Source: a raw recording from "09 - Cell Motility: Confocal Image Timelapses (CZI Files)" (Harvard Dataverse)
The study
Live cells with a constitutive red reporter were imaged hourly in hydrogels under three conditions (Control, Stiff, CondMed; inferred to mean untreated, gel stiffening and conditioned medium), three gels each and three fields per gel, in four sessions. Species, cell type and gel composition are not stated; 3D culture is inferred.

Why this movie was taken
It is one of many recordings collected for cell tracking, not chosen for any event. It shows CondMed, gel 2, field 2, labelled hours 15-24: 10 frames, 1 h apart, 10x/0.30 confocal. Both panels show the same 639 µm field (1.07 µm/pixel). Left, grey: red reporter, maximum projection of 27 planes (nominal step 5.67 µm), so depth is lost. Right: that signal in red over middle-plane brightfield, used by the authors to track gel drift. Drift is uncorrected: shared motion is gel or stage drift, and cells may brighten or fade by changing depth. Brightest parts saturate. Lack of red does not mean lack of reporter. Large round brightfield outlines are unidentified. Hour 0, treatment timing and dose are unknown.

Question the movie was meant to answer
Do individual cells move or change shape over these hours, apart from drift of the whole field, and by how much?

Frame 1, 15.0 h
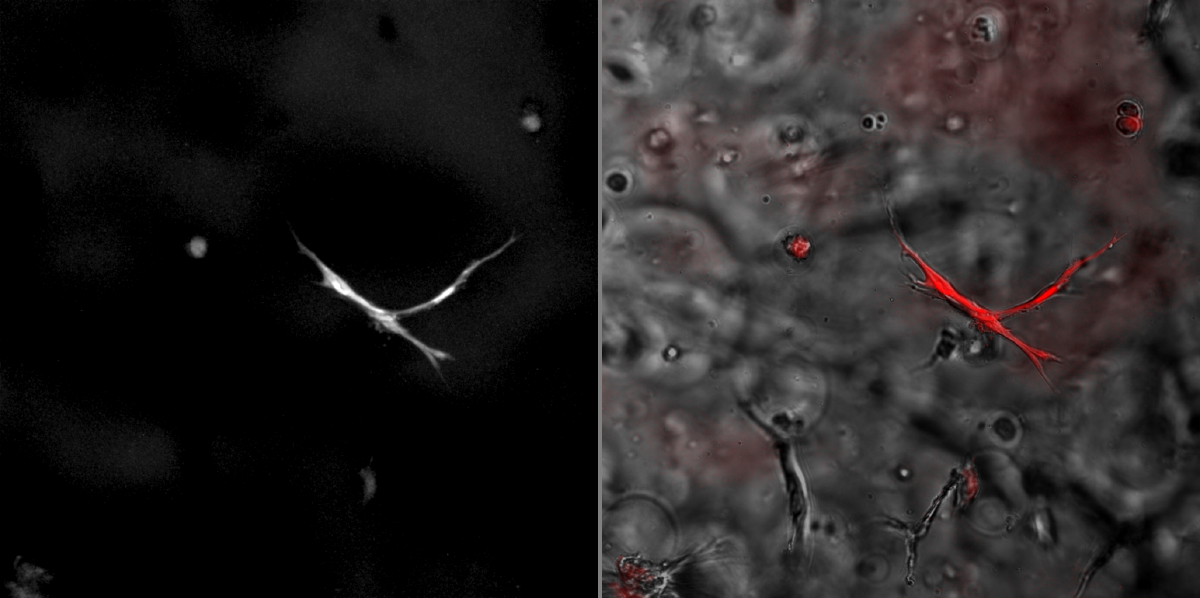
These are living cells, probably embedded in a 3D hydrogel. To move through such a matrix, a mesenchymal-type cell typically extends actin- and microtubule-supported protrusions, grips the gel through integrins, pulls with actomyosin, and opens space by degrading or deforming the network. Conditioned medium carries factors secreted by other cells, which could alter any of these steps. The reporter shows cell shape but not adhesion, force or signalling, so the test here is whether cells extend, retract or travel relative to their neighbours.

At 15 h some cells are already well spread, so the matrix evidently permits elongation. The brightest structure spans over 200 µm and has a long side arm and forked, tapering ends. That arm has its own bright thickening, so this may be two elongated cells touching or overlapping rather than one branched cell; the projection cannot separate them in depth. Two compact, rounded reporter-positive bodies, roughly 20 µm across, lie apart from it and could be unspread, dividing or dying cells. The isolated one sits inside a larger round outline about 45-50 µm wide, perhaps a pocket in the gel, and the other touches an unlabelled partner. A third, dimmer oval body about 28 µm long lies against the upper end of a weakly labelled branched cell and may be a separate small cell. Brightfield also reveals other elongated cells with little or no reporter signal, so fluorescence undercounts the population. One frame gives shape but not motion; these scattered cells will serve as references for separating migration from gel drift.

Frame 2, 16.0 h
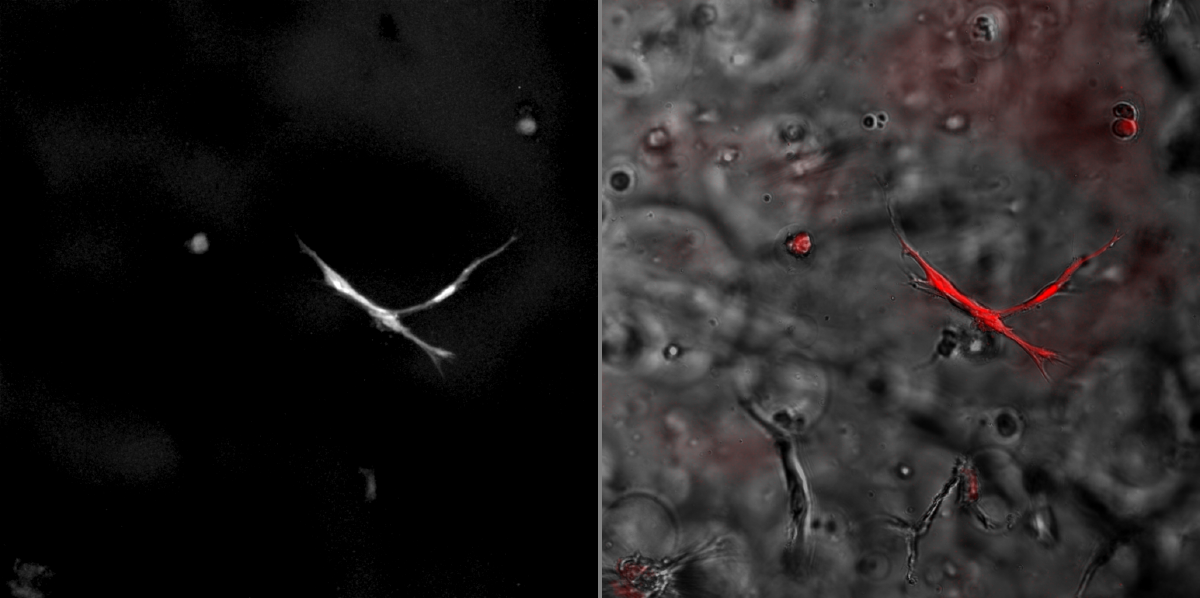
The bright branched structure mostly holds its place over this hour. Its main shaft, junction and side-arm tip move only a few micrometres, much as neighbouring bodies do, so that is largely drift. Its forked end does change: the longer prong appears about 10 µm shorter while the other stays extended. Probably one protrusion lost grip or was pulled back without the body following, so this is remodelling rather than migration.

The small reporter-positive body beside the weakly labelled branched cell shows the clearest difference: a curved process roughly 35 µm long now runs from its lower end along the round outline next to it. That outline and the debris around it look as they did an hour ago, so a new protrusion is likelier than an old arm coming into focus. Probably actin assembly drives a thin extension along the surface of the round object. The process carries no detectable reporter, so its owner is not certain; the small body is the nearest candidate.

Of the rounded cells, the isolated one moves little beyond the field. Both members of the touching pair shift together by about 5 µm relative to the gel, and neither spreads. The pairing could reflect an earlier division, but none is seen here.

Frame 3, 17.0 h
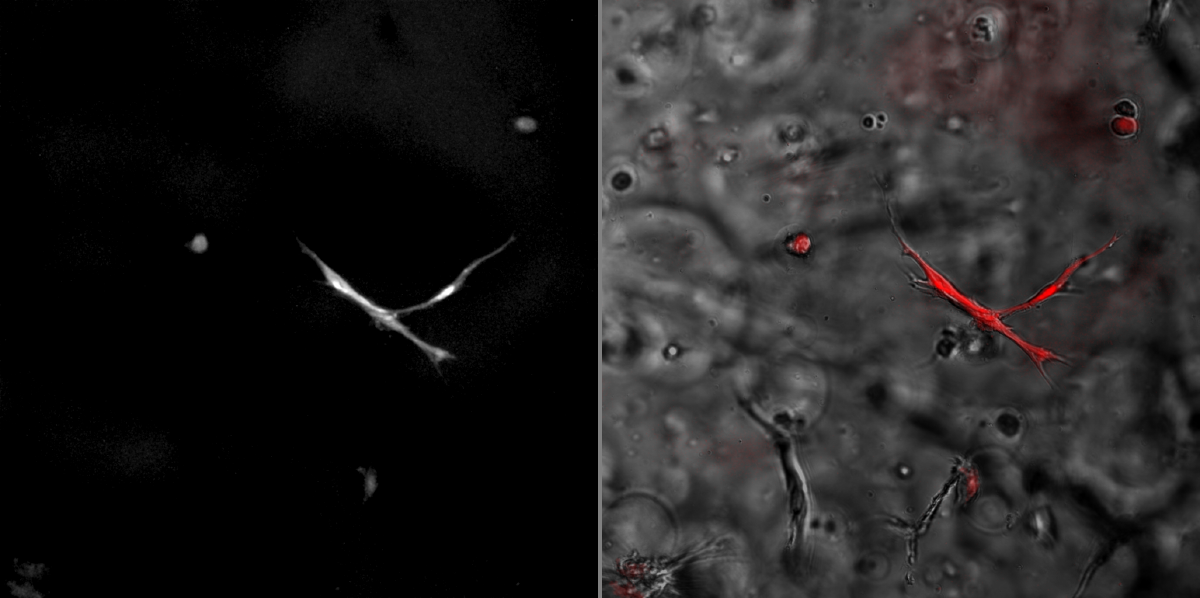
The bright branched structure again remodels one end while its body stays anchored. The main shaft, junction and side-arm thickening hold to within a few micrometres. At the forked end, the split between the prongs moves outward by roughly 10 µm and the tip fills into a small triangular fan, while the right prong's tip barely shifts and the lower one reaches perhaps 5 µm farther. Probably cytoplasm and actin-rich membrane are filling in between prongs that still grip the gel. This suggests the end is still being remodelled rather than withdrawn, but there is no net migration.

The small reporter-positive body has lost the curved process seen beside it at 16 h. The round outline it followed and the debris at the outline's far side stay equally sharp, and the scene there returns to its 15 h appearance, so this is a real withdrawal rather than a focus change. A process of about 35 µm therefore came and went within two hours, probably a protrusion that failed to make lasting adhesions and was pulled in.

The labelled member of the touching pair looks slightly more oval but stays beside its partner. Neither rounded cell spreads.

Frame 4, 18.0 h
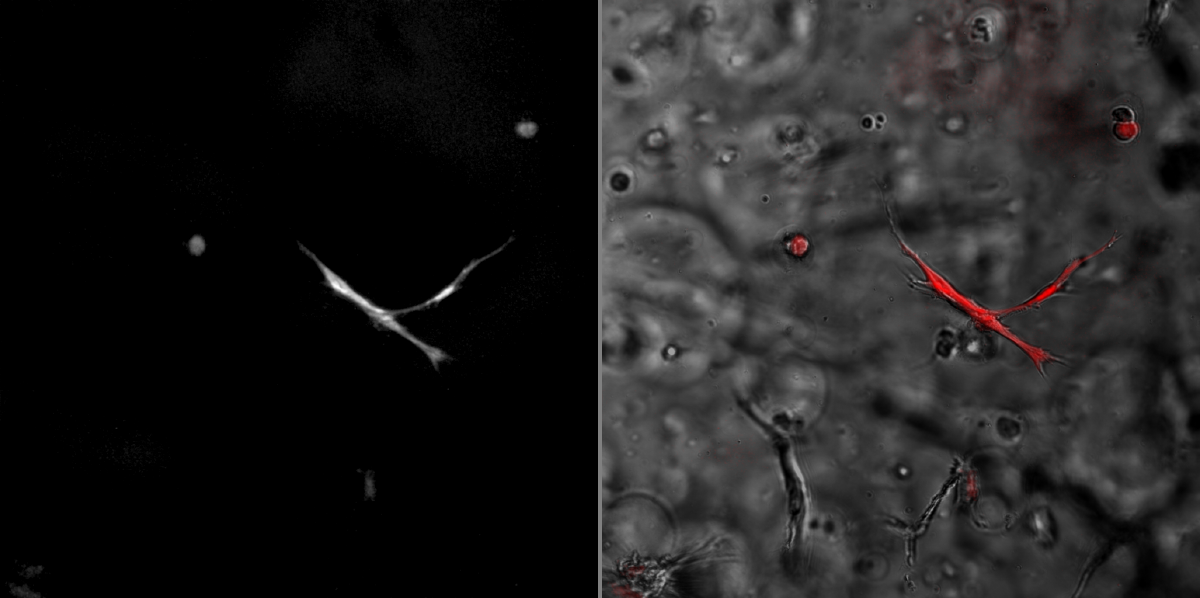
The bright branched structure is now withdrawing its forked end while the rest of it stays anchored. The lower prong's tip moves back by roughly 10-15 µm and the right prong by a few micrometres, yet the shaft, junction and side-arm thickening again move only slightly. The prong also shortens in the projected reporter signal, so retraction is more likely than a simple brightfield focus change, although the thinnest tip could fall below detection. Probably grip on the gel gave way and actomyosin pulled the prong in. This weakens my 17 h reading that the end was not being withdrawn: it now looks like repeated extension and retraction without net travel of the body.

A fine curved process is back beside the small reporter-positive body, again following the wall of the round outline, while that outline and nearby debris are unchanged. Probably the cell is probing the same surface a second time, which a firm or adhesive interface would encourage.

The touching rounded cells shift together by about 5 µm, while the faint oval outline around them stays put. They are therefore moving within a space in the gel rather than being carried by it, either passively or by weak contractions of their own. Neither spreads, so active migration is not shown.

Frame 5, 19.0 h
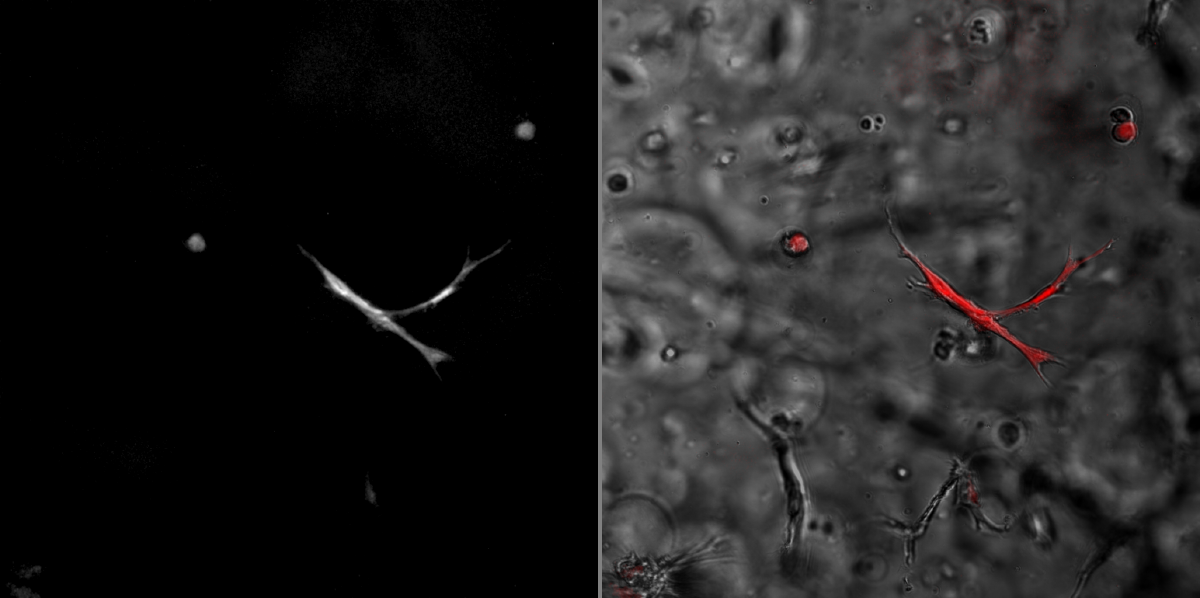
The side arm of the bright branched structure puts out a new reporter-filled protrusion this hour. A spur roughly 15-20 µm long rises from it beyond the bright thickening, and it shows in both brightfield and the projected reporter, so focus alone is unlikely to explain it. A faint line without detectable reporter already marked much the same path from 15 to 18 h, so the spur may be thickening a fine filopodium or retraction fibre, or growing along a strand of matrix, rather than entering untouched gel. The arm's own tip draws back by about 10 µm. Probably actin assembly is building the spur while grip weakens at the old tip, so the cell tests a second direction; whether the spur will hold is unknown.

At the forked end, the lower prong re-extends by almost 10 µm, supporting repeated extension and retraction rather than lasting withdrawal. The shaft, junction and thickening shift only a few micrometres, so there is still no net migration.

Beside the weakly labelled branched cell, the curved process now reaches the debris at the far side of the round outline, with a second short branch near its middle. Its surroundings have not changed focus, so this is further extension. The small reporter-positive body at its base dims much more than the bright structure does, as would happen if its contents were spreading into a thinner shape. The rounded cells remain unspread.

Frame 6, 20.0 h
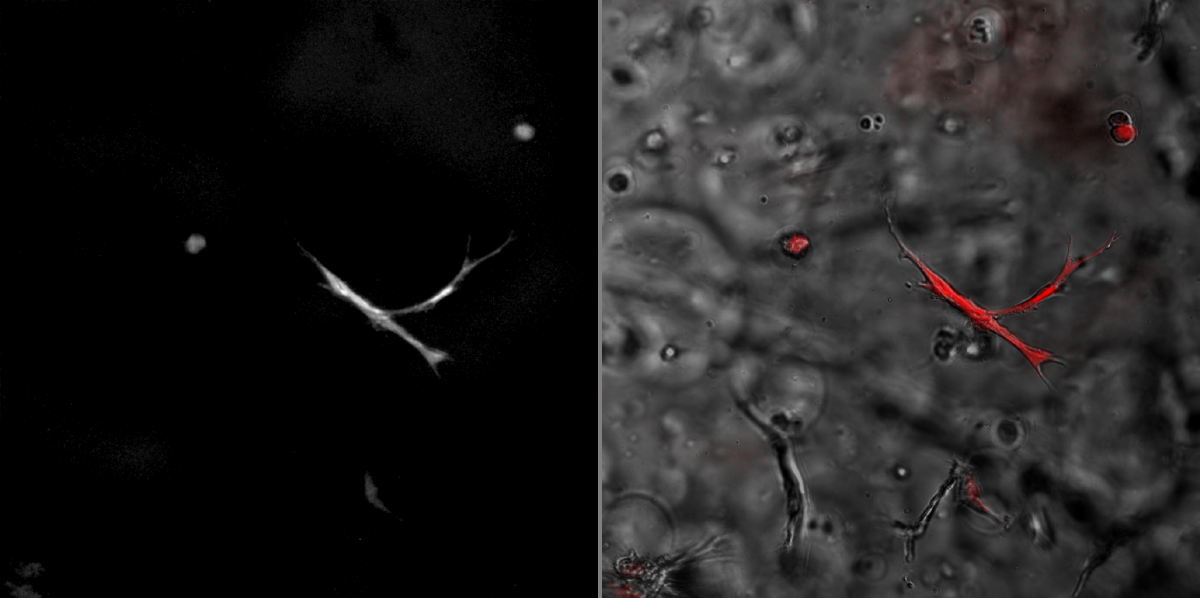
The side arm of the bright structure is now extending both branches at once. The spur that appeared at 19 h lengthens from roughly 18 to nearly 30 µm, and the arm's original tip recovers about 9 µm. The junction and the arm's bright thickening move by only a micrometre or so, so drift cannot explain either gain. Probably actin assembly outpaces retraction at both tips, with the spur gripping well enough to persist. This weakens my 19 h idea of a switch away from the old tip, which looks more like fluctuation. The forked end is nearly still and the body has not advanced: this is exploration without migration.

The small reporter-positive cell beside the branched cell now fills its process: reporter runs unbroken from the compact body along a tapering extension, about 60 µm from end to end, to the debris at the far side of the round outline. This ties the process to the labelled cell rather than to the branched one. The process also lies straighter than at 19 h, cutting across the outline instead of bending round its wall, as if it were anchored at its tip and pulled taut. Tension is a guess, since the reporter does not report force. The rounded cells remain unspread.

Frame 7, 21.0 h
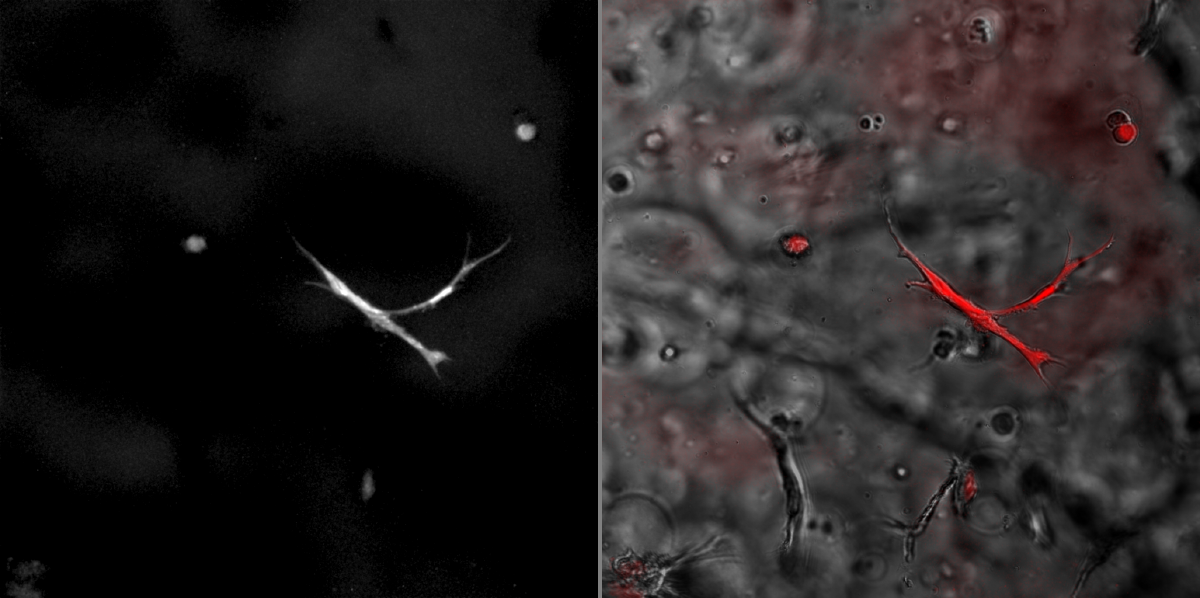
The bright branched structure now shows a longer side process near its unforked end, opposite the fork. Its reporter signal grows from a short nub to a thin arm, reaching about 14 µm farther while the nearby shaft and junction barely move, and brightfield shows the same lengthening. Probably actin-driven extension carries cytoplasm outward. A thin reporter-positive process already stood at this site from 15 to 17 h and had shrunk to a nub by 18-19 h, so the cell is extending again from an old site rather than opening a new one. Diffuse signal also rises across the field, which may exaggerate the gain slightly.

The side arm stops advancing: its original tip is level or slightly withdrawn and the spur holds its length, suggesting the spur is at least briefly stable. The fork is nearly still, so there is again no net migration.

The small reporter-positive cell withdraws the long process it held at 20 h and becomes a compact patch, its centre drawing back about 8 µm. The reporter tail is gone although detection has improved, and the round outline is again bare and sharp, so this is retraction. Probably the tip lost its grip before the body could follow. The rounded cells remain unspread.

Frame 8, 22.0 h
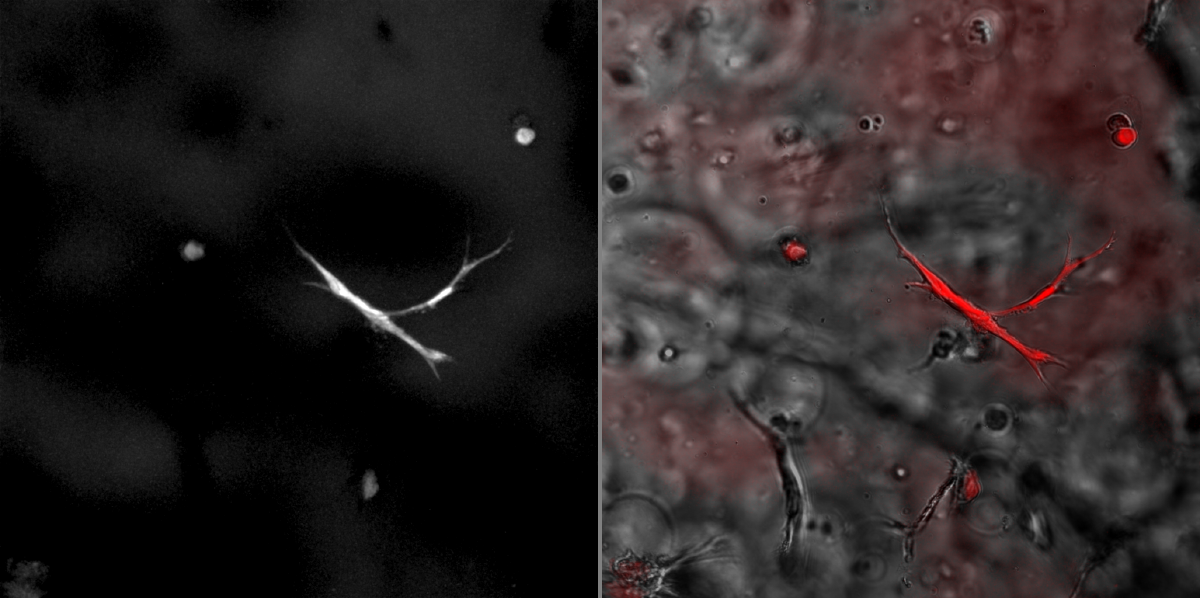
The bright branched structure is still reshaping its ends without advancing. The side arm's original tip extends by about 6 µm, while its spur, junction and thickening hold within a few micrometres, so the spur continues to look stable. At the fork, the triangular web between the prongs narrows and the split deepens while both tips stay put, probably because the membrane between two gripping points is being drawn back.

The long process at the unforked end gains 15-20 µm of reporter signal, but brightfield already showed it reaching that far at 21 h, so this is mostly better detection. The side process below it keeps its new length.

The small cell beside the weakly labelled branched cell stays compact and pulls in the last stump of its process. Its reporter brightens more than the bright structure's does, as expected if it is rounding up and thickening.

The isolated rounded cell shifts about 7-8 µm, but the round outline enclosing it does not move, so the cell is moving inside its pocket rather than with the gel. The touching pair likewise shifts about 4 µm inside its stationary oval outline. Neither spreads; passive settling within the space or contraction of the cell itself could explain this, and active migration is not shown.

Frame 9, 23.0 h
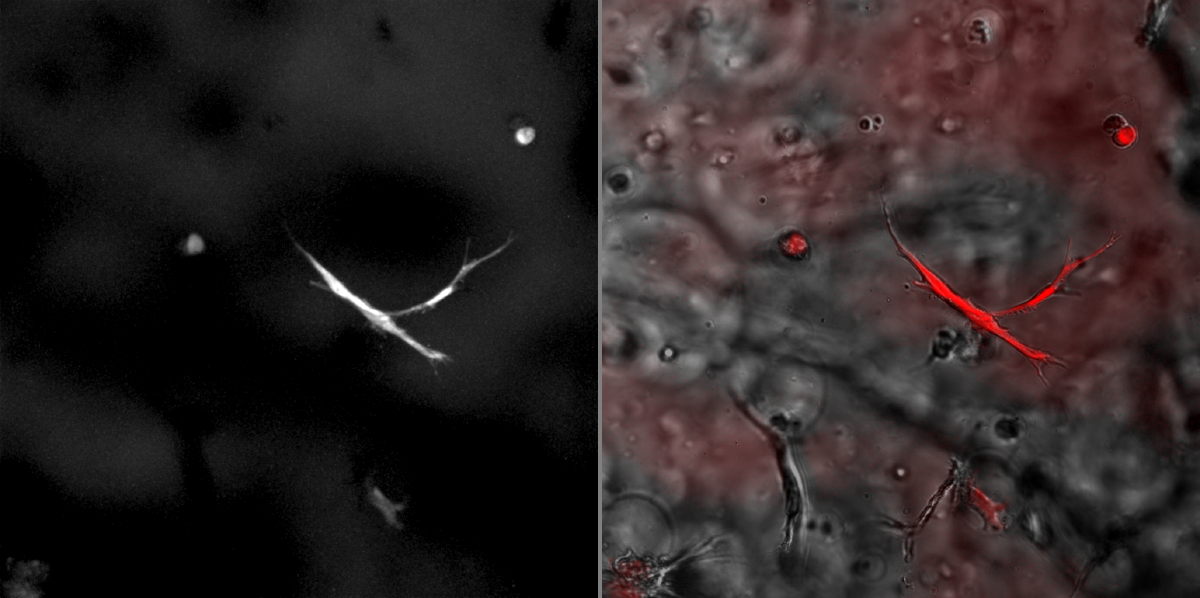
The small reporter-positive cell beside the weakly labelled branched cell now polarizes and moves, the clearest sign of migration so far. It changes from an oval roughly 30 µm long to a forked spindle of 50-60 µm, and its centre shifts about 25 µm away from the branched cell, which stays put. It takes the course along the round outline that its process explored at 16 and 18-20 h, so the body now follows where only protrusions had gone before. Probably actin-driven protrusions pull the cell forward through adhesions at that interface. Neighbouring objects keep both position and focus, so drift and a depth change do not explain it.

An unlabelled rounded body nearby shifts about 15 µm in the same general direction, but debris and outlines between the two do not move, so this is its own displacement rather than a local shift of the gel.

The bright structure stays anchored while its side process at the unforked end withdraws about 6 µm and the lower prong thins, losing most of its reporter. The isolated rounded cell moves back about 7-8 µm to where it lay at 21 h inside its unmoving round outline, so last hour's shift was a reversible wobble. It does not spread.

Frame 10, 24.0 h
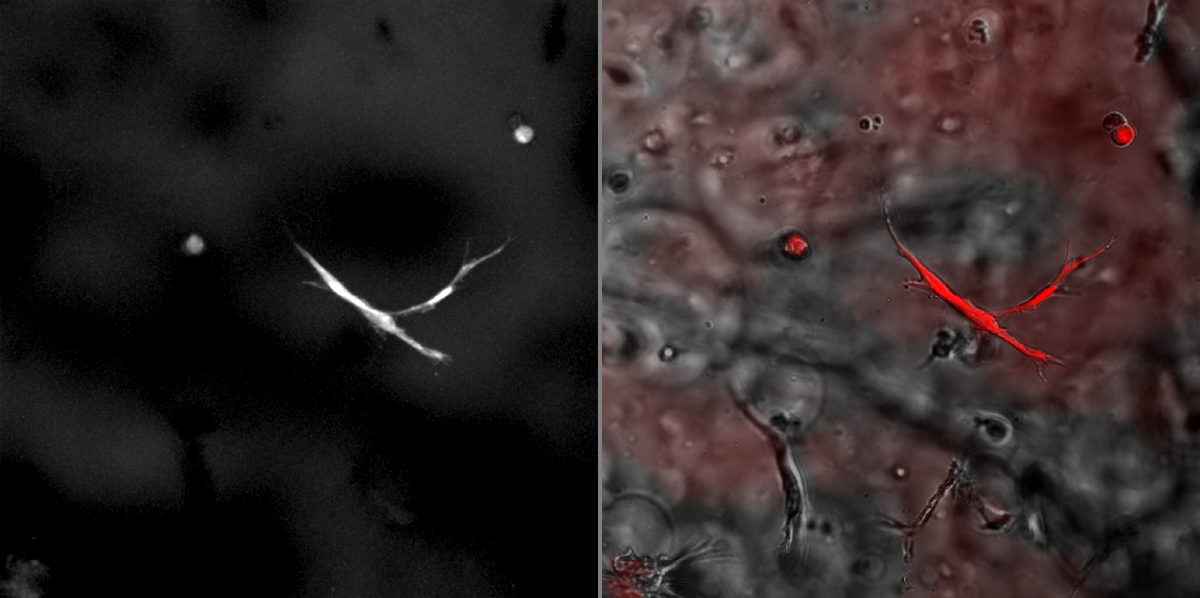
The small reporter-positive cell loses most of its signal, although the other labelled cells stay bright. At the leading end of its 23 h spindle, against the far wall of the round outline, brightfield now shows a compact crescent about 30-35 µm wide with a thin tail back toward the branched cell, and the faint remaining reporter lies there too. If this is the same cell, its rear has drawn up and its centre has gone roughly 20 µm farther, so movement continued for a second hour. A sharp outline in the middle plane makes leaving the imaged depth a poor explanation. Loss of cytosolic reporter through a failed membrane is possible, as is thinning, though the compact shape argues against thinning; an unlabelled neighbour in the same spot cannot be excluded. The unlabelled rounded body nearby moves away again by about 15 µm while the gel around it stays still.

The bright structure stays anchored. Its side process near the unforked end re-extends by roughly 7 µm, making good last hour's loss, probably through renewed actin assembly. The spur holds. At the fork the right prong keeps its outline, but the lower one shortens by perhaps 7 µm and becomes kinked, with only a speck of reporter left, so it is probably being withdrawn.

The rounded cells remain unspread. Over nine hours, protrusions here repeatedly changed by 5-20 µm, and in the small cell by more; sustained migration was not shown.

